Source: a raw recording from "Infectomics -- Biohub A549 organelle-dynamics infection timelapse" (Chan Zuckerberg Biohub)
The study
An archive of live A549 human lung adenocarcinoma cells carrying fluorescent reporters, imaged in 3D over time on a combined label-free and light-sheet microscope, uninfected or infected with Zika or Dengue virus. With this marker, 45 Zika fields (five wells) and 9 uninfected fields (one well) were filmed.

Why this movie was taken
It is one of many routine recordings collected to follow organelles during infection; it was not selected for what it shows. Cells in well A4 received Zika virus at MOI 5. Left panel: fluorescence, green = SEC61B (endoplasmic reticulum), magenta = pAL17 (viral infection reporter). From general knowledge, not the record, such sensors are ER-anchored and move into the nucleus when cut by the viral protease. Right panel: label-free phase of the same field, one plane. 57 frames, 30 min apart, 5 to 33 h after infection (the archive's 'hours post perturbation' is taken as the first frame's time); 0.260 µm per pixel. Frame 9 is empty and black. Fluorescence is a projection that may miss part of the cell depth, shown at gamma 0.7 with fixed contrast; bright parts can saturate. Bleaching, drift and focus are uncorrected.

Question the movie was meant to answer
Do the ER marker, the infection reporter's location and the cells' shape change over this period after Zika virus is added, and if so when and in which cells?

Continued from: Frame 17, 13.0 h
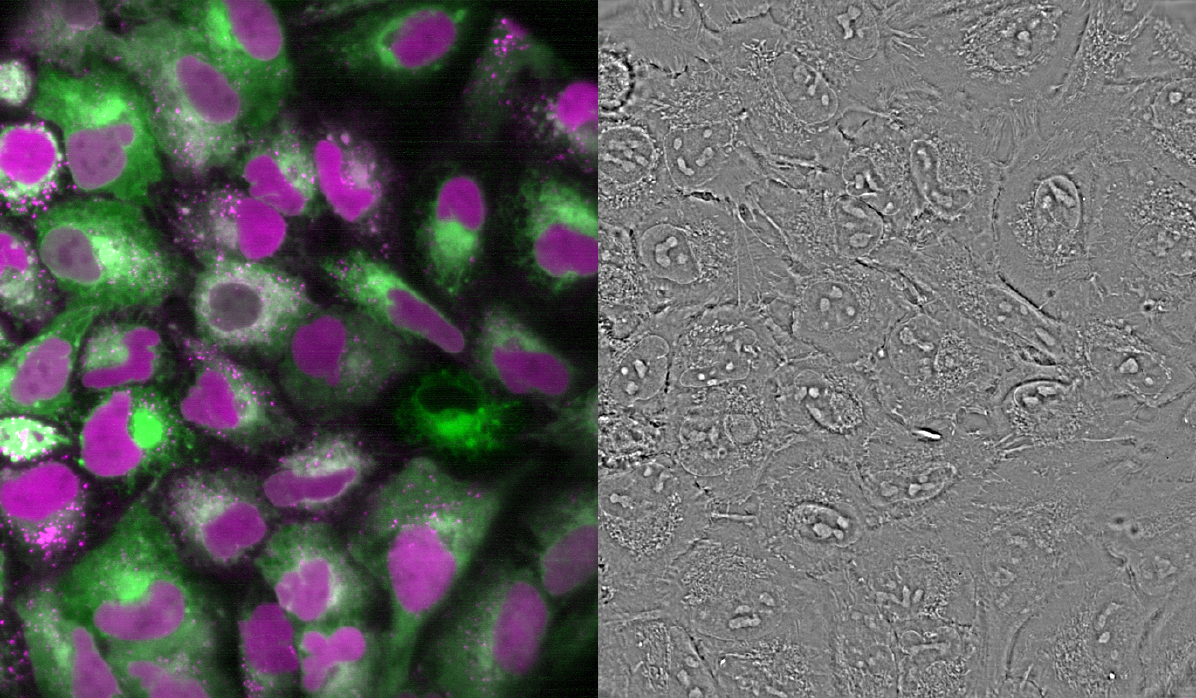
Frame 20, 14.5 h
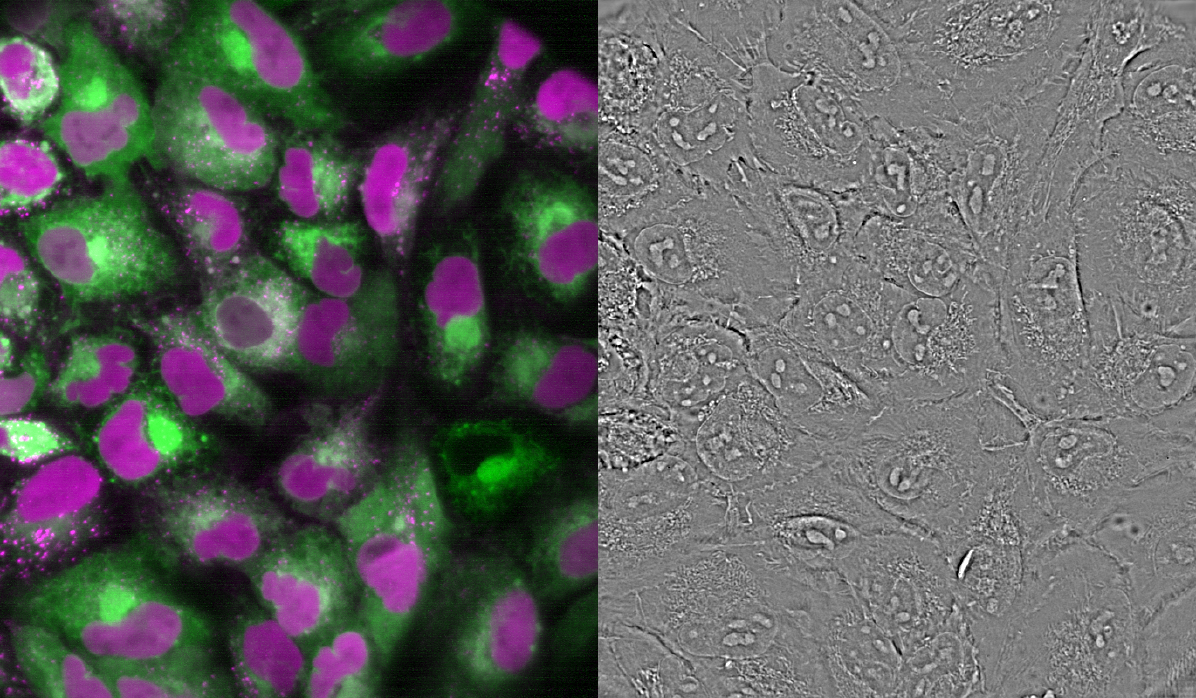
The ER is gathering into compact, rounded masses beside nuclei, now in several separate cells. In the right-of-centre cell, a diffuse SEC61B cap tightens over the interval into a discrete ball pressed into the nucleus. The SEC61B-bright cell forms a similar body while spread, so whole-cell contraction cannot be the only cause. Zika replication membranes probably explain this, though overexpressed SEC61B could also stack ER. Because that cell has little or no pAL17, its dark nucleus says nothing about infection.

The elongated SEC61B-rich cell contracts and its nucleus folds; here shortening could cause the deformation. Its lower neighbour's nucleus becomes concave facing paler ER.

The lower-central cleavage candidate keeps its labelled nucleus, which has shrunk and become notched, while the central cell's nucleus stays dim. Cells therefore still differ in reporter state.

Of the two compact left-edge cells, the upper now shows a pAL17-filled nucleus. The lower remains compact after 1.5 h, longer than earlier divisions, favouring damage or mitotic arrest.

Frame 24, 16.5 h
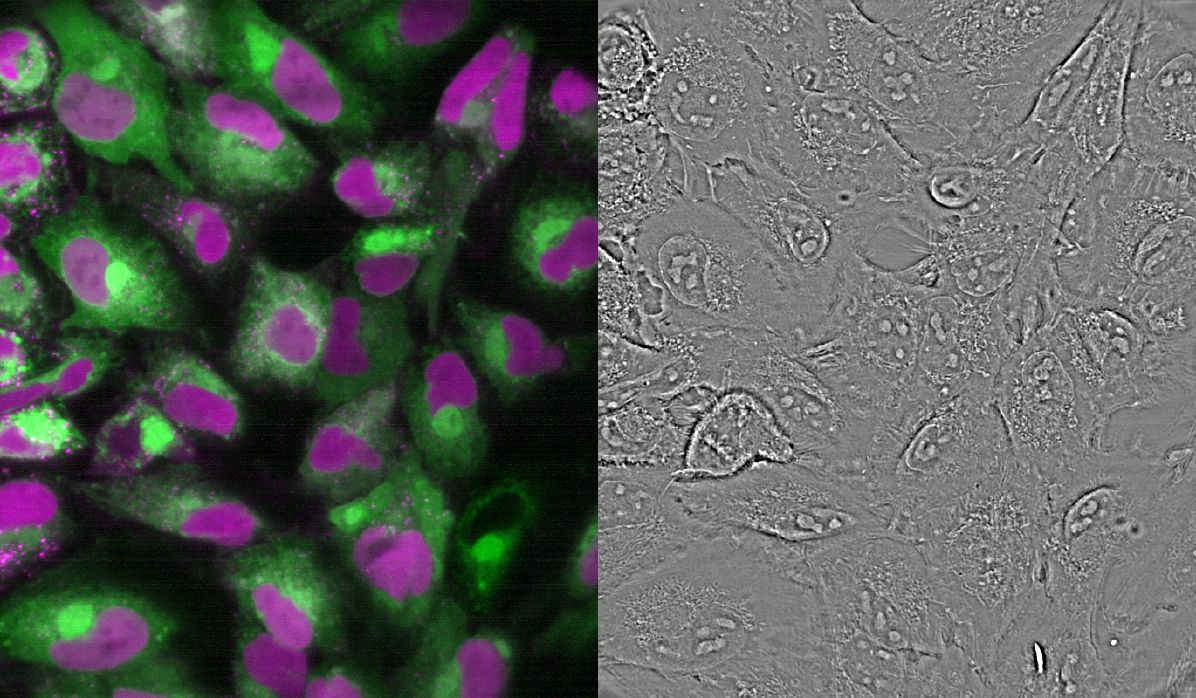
Reporter release reaches a late cell, while another cell carrying a large ER mass enters mitosis. The central cell, whose nucleus stayed dim within labelled ER, fills that nucleus with pAL17 between 15 and 16.5 h while its envelope stays intact. Nuclear signal rises by about 60% as ER signal falls by nearly a third, and no mitosis intervenes, so protease cleavage is the best reading. It follows several neighbours that switched hours earlier, so release is unsynchronised.

The left-central cell with the compact SEC61B mass is dividing. By 16 h it has pulled in to a sharp edge with a plate-like chromosome band in phase, and its nuclear pAL17 has dispersed around a dark chromosomal zone, as in earlier mitoses. At 16.5 h it is compact, with the SEC61B mass still intact beside that zone, so the mass survives nuclear envelope breakdown.

The right-of-centre ER ball dims and becomes ring-like. Zika replication compartments are usually toroidal in other work (PMC13517270), so this fits one but is not specific to it. The upper-left cell's ER mass instead fades as its nucleus rounds, so these masses can disperse or leave the projected depth. The SEC61B-bright cell narrows again.

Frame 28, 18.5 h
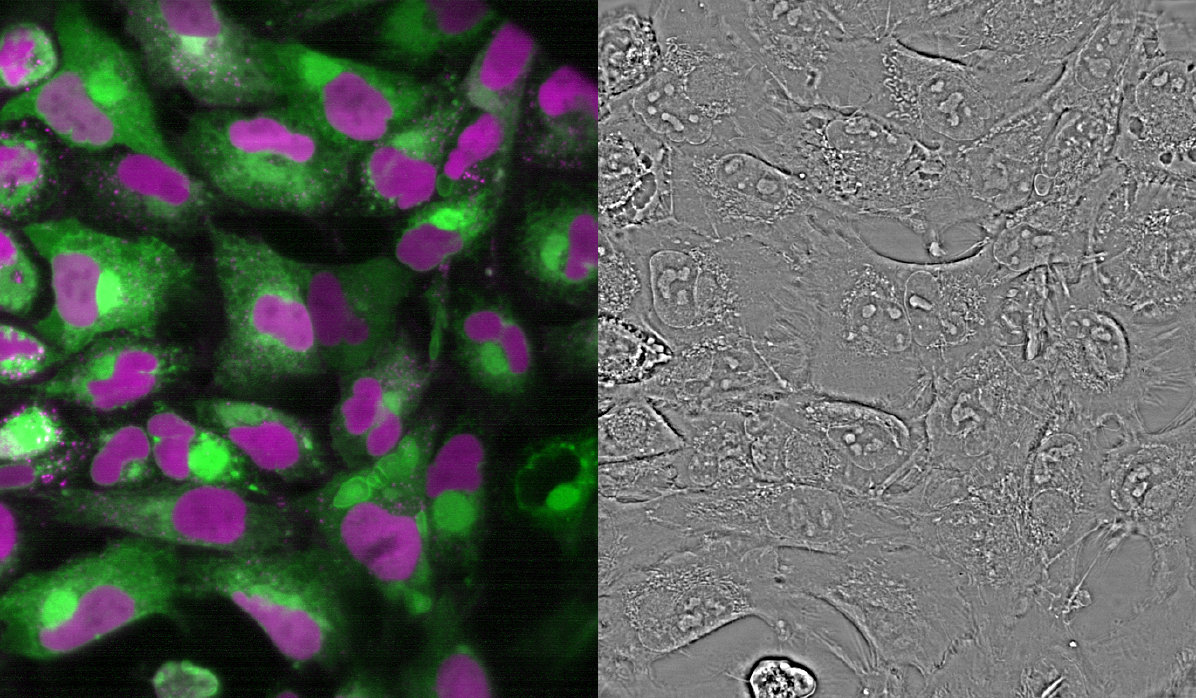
The left-central cell completes its division and hands its ER mass to one daughter. By 17 h pAL17 has re-entered two small nuclei, and by 18.5 h both daughters have lobed, envelope-bound nuclei. The compact SEC61B mass passes whole to one of them. It is therefore a cohesive body, whether replication membrane or stacked ER, and it does not stop division.

Elsewhere these masses grow or multiply. The right-of-centre ring fills into a larger ball, an upper-left cell condenses ER beside a newly notched nucleus, and the lower-central cleavage candidate accumulates several rounded ER bodies. Without dividing, its neighbour folds its nucleus into two lobes around an ER patch.

The central cell keeps filling its nucleus with pAL17 while it spreads and its ER signal fades further, so whole-cell compaction cannot explain the signal and cleavage remains the better reading.

A blebbed, refractile cell appears at the bottom edge at 17.5 h and smooths by 18.5 h; it is probably dying or detached, but its origin is unseen.

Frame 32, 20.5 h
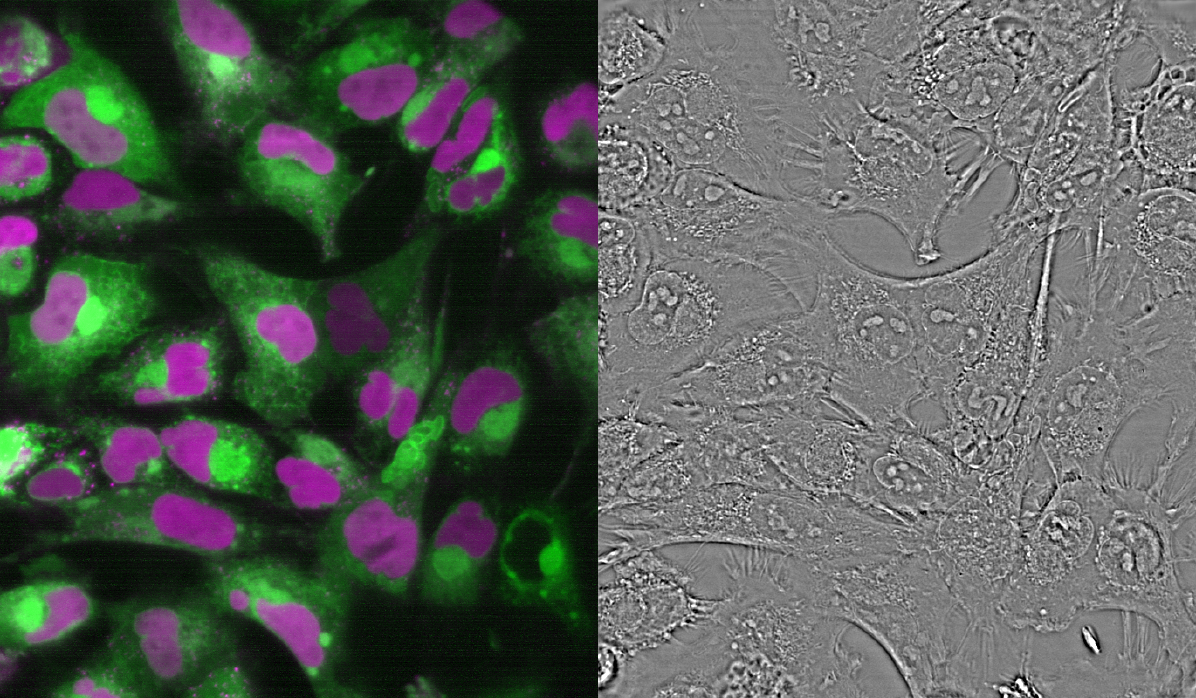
A cell carrying a large perinuclear ER mass again divides normally, so at about 20 h such a mass does not block the cell cycle. The lower-left SEC61B-rich cell draws in by 19 h around a chromosome plate, with pAL17 dispersed around the dark chromosomal zone. By 19.5 h it is two cells, and by 20 h both have rebuilt nuclei holding the reporter. The SEC61B mass stays compact throughout and goes to one daughter, as in the left-central division. Uneven inheritance probably reflects a single cohesive body, whether replication membrane or stacked ER. Nuclear pAL17 in these daughters is re-import, not new evidence of cleavage.

In non-dividing cells, nuclei keep yielding to ER. A right-hand cell's cleft nucleus becomes a crescent around its mass, a lower cell's nucleus buds a small pAL17-containing lobe that looks separate by 20.5 h, and an upper-right nucleus becomes multilobed as its cell compacts and shifts.

The central cell retains nuclear pAL17, still consistent with cleavage. The rounded ER bodies lie inside the lower-central cleavage candidate, above its labelled nucleus, where they gather into a convoluted cluster with outlines visible in phase. Probable reporter release and several ER bodies thus coincide in one non-dividing cell.

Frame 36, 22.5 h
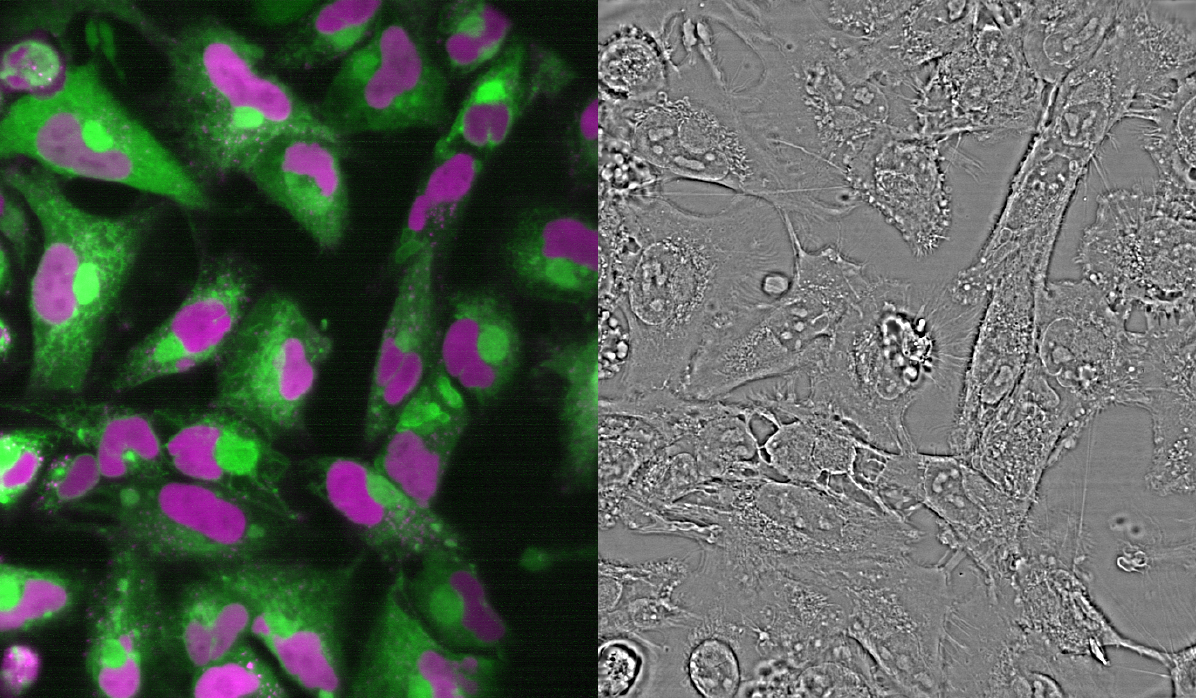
Cell loss and cell retraction are now opening the monolayer. The central cell's faintly labelled neighbour keeps its notched nucleus and spread ER until 22 h. By 22.5 h the nucleus is gone and a refractile, blebbed body with little fluorescence lies where it was. This is probably death, although detachment could look similar, and the body may simply sit outside the projected depth. The cell had no obvious compact SEC61B mass, so its death cannot be tied to ER condensation. Blebbing alone is not death: the right-of-centre cell with the large ER ball blebs strongly at 22 h, yet is flat again at 22.5 h with nucleus and ball intact.

The central cell, whose nucleus filled with pAL17 by 16.5 h, now gathers ER against it: the nucleus dents at 21 h and is a narrow crescent by 21.5 h. Here probable cleavage came before strong nuclear deformation, though contraction may contribute. A top-centre cell likewise tightens diffuse ER into a small ball as its nucleus elongates.

Nearly all reporter-positive interphase cells hold most pAL17 in the nucleus, unlike at 5 h, consistent with unsynchronised cleavage. The SEC61B-bright, dark-nucleus cell seems to migrate out of view, while survivors narrow or align, suggesting traction and motility.

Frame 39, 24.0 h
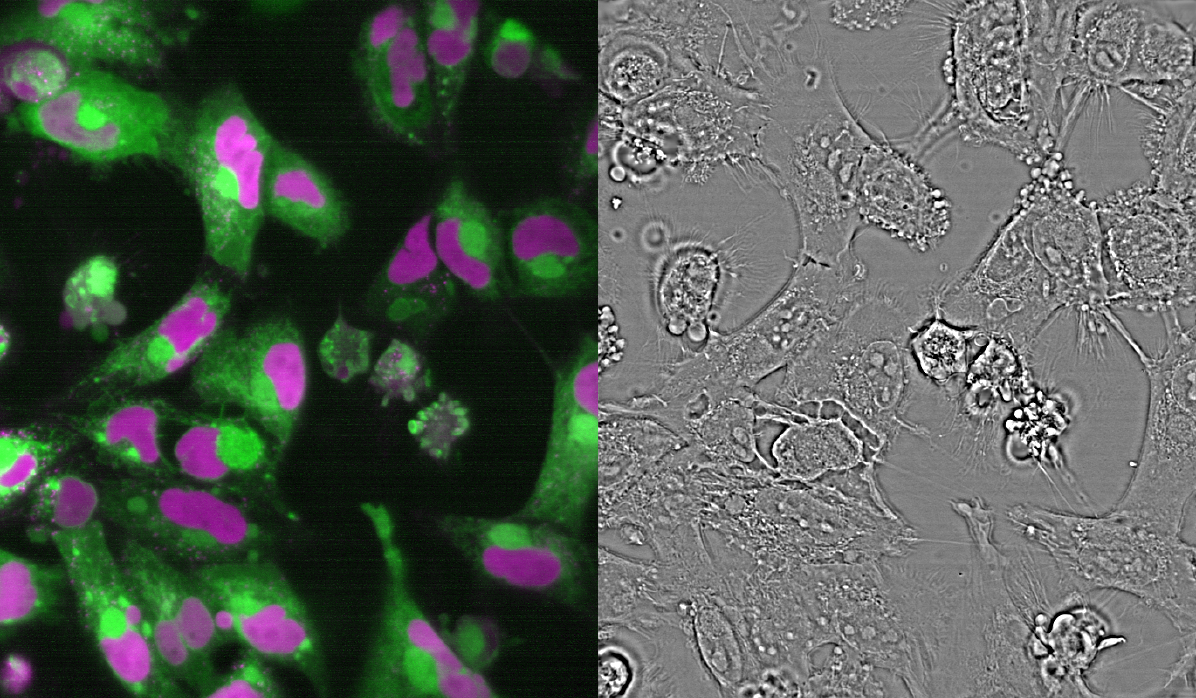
Cell death now accelerates, and it reaches cells with probable reporter cleavage and compact ER. The lower-central cleavage candidate, with a pAL17-filled nucleus and several ER bodies at 22.5 h, is a blebbed SEC61B-containing body by 23 h. Its two-lobed neighbour's pAL17 spreads around shrunken nuclear remnants at the same time, and by 23.5 h that cell has collapsed too. Fast blebbing with nuclear breakdown fits apoptosis, probably a Zika cytopathic effect. The refractile body from 22.5 h now shows SEC61B fragments and a pAL17 remnant. A lower-right cell also loses its labelled nucleus and becomes refractile by 24 h.

A left cell with a large ER mass behaves differently. By 23 h its nuclear reporter has dispersed through a contracted cytoplasm, and at 23.5 h it is a round cell on retraction fibres with the mass intact. By 24 h it is compact, with balloon-like blebs at the end away from the mass. No daughters are visible yet, but envelope breakdown and rounding match earlier mitoses better than the collapse of its neighbours.

Others with similar ER masses survive; the upper-central nucleus only folds more deeply. ER condensation therefore precedes some deaths without fixing their timing.

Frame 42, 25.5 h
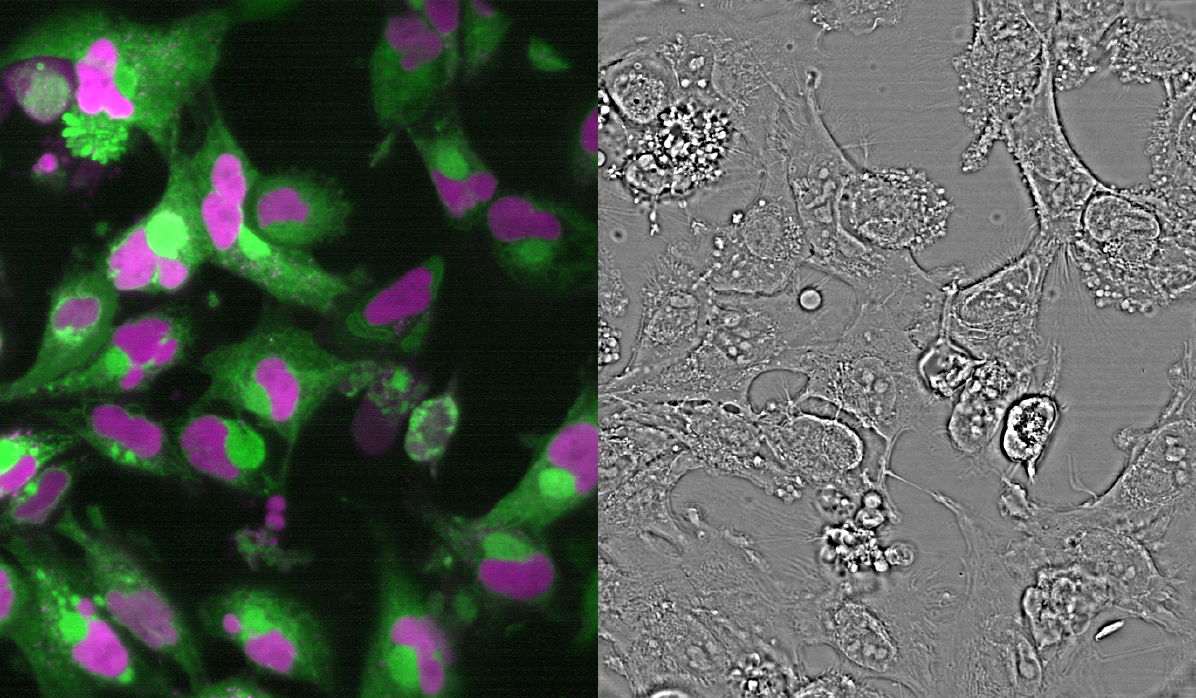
Division and death now run side by side. The left cell that had rounded with a large ER mass is two spreading daughters with dispersed pAL17 by 24.5 h, and by 25 h both have reporter-containing nuclei. Balloon-like blebs therefore do not identify death by themselves, and mitosis continues at about a day after infection. As in the two earlier cells that divided with a mass, its SEC61B body passed to one daughter, whose nucleus is lobed around it; the other has only a thin perinuclear ER rim and a dimmer nucleus.

Two other cells probably die, each abruptly. The upper-left cell with a compact ER mass and pale crescent nucleus is intact at 24.5 h but by 25 h is a SEC61B-rich blebbed body without a recognisable nucleus. A lower-central cell with a smooth, pAL17-filled nucleus and no large mass breaks down between 25 and 25.5 h into refractile blebs and round pAL17 fragments, fitting apoptosis. A large ER mass is thus neither necessary nor sufficient for prompt death.

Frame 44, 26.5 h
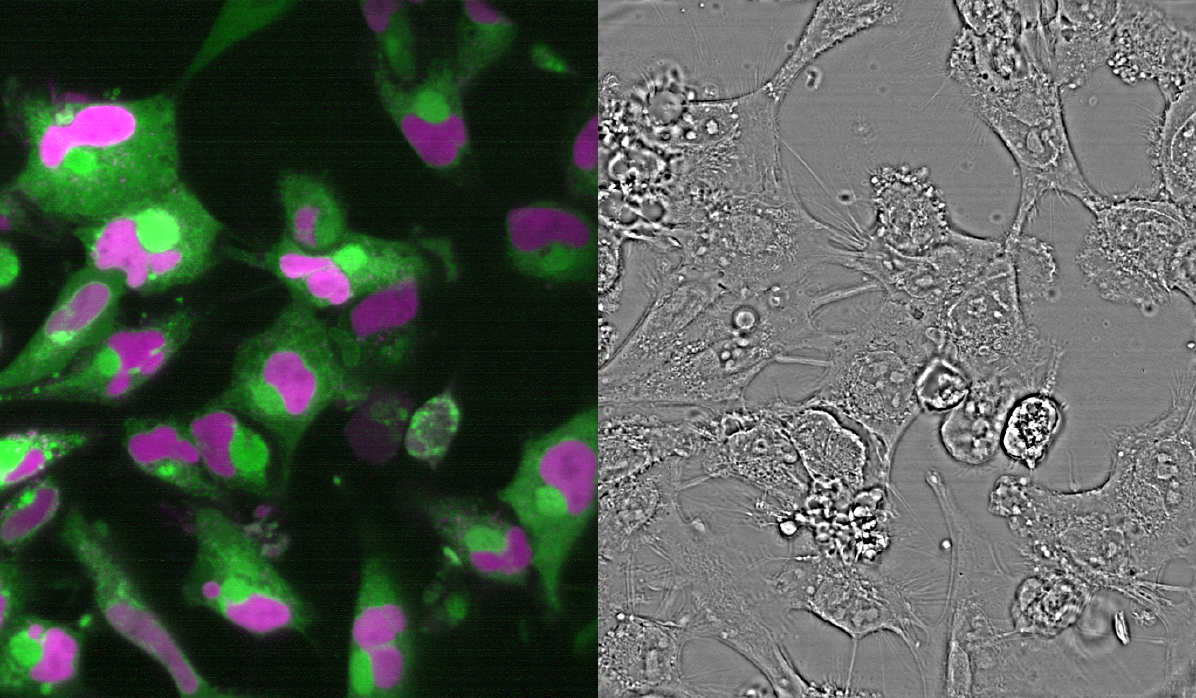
No new division or death is clear this hour; surviving cells reorganise their ER and contract while dead cells lose contents. The left-central daughter that missed the SEC61B mass gathers its perinuclear rim into a cap by 26 h and a compact patch at one nuclear end by 26.5 h. Uneven inheritance therefore may not spare a cell: ER condensation can apparently restart, probably through ongoing replication, though overexpressed SEC61B could restack. Its sister keeps the large ball and lobed nucleus.

The upper-central cell withdraws its long upper process and rotates its folded nucleus, with the ER ball still attached, leaving thin strands to its neighbour. Its round neighbour also narrows as its nucleus becomes a crescent, and a lower-right cell shrinks around a newly cupped nucleus, so contraction contributes to nuclear bending.

The lower-central apoptotic body remains refractile but loses most pAL17 fragments, suggesting late leakage or degradation. The upper-left SEC61B-rich body largely vanishes from fluorescence by 26 h, by rupture or displacement beyond the projected depth.

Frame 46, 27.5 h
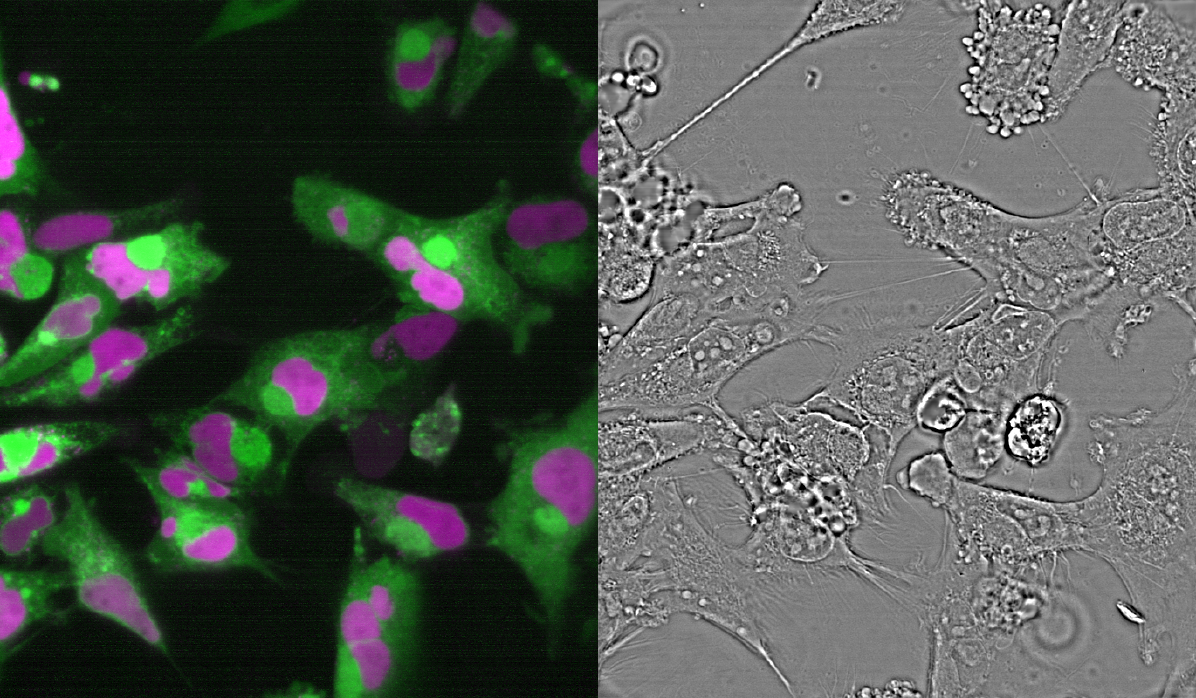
Surviving cells are mainly contracting, moving and re-spreading this hour; no clear division or new confirmed death appears. The upper-right cell with an ER ball above its nucleus loses its lower attachment by 27 h. It recoils upward on a thin tether and blebs strongly, yet at 27.5 h keeps the ball and pAL17-filled nucleus. This could be early apoptosis or blebbing from high cortical tension.

The upper-central neighbour with the narrow crescent nucleus argues for caution: its blebbed, compact body flattens and elongates by 27.5 h, although its nuclear reporter area stays small against a rounded ER region. The lower-right cell also re-extends and its cupped nucleus returns to an oval, so that bend depended at least partly on contraction.

The left-central ER ball and its partner's patch persist while both cells move, supporting stable bodies. The large upper-left cell migrates largely out of view, and lower-central survivors crowd around the apoptotic remains.

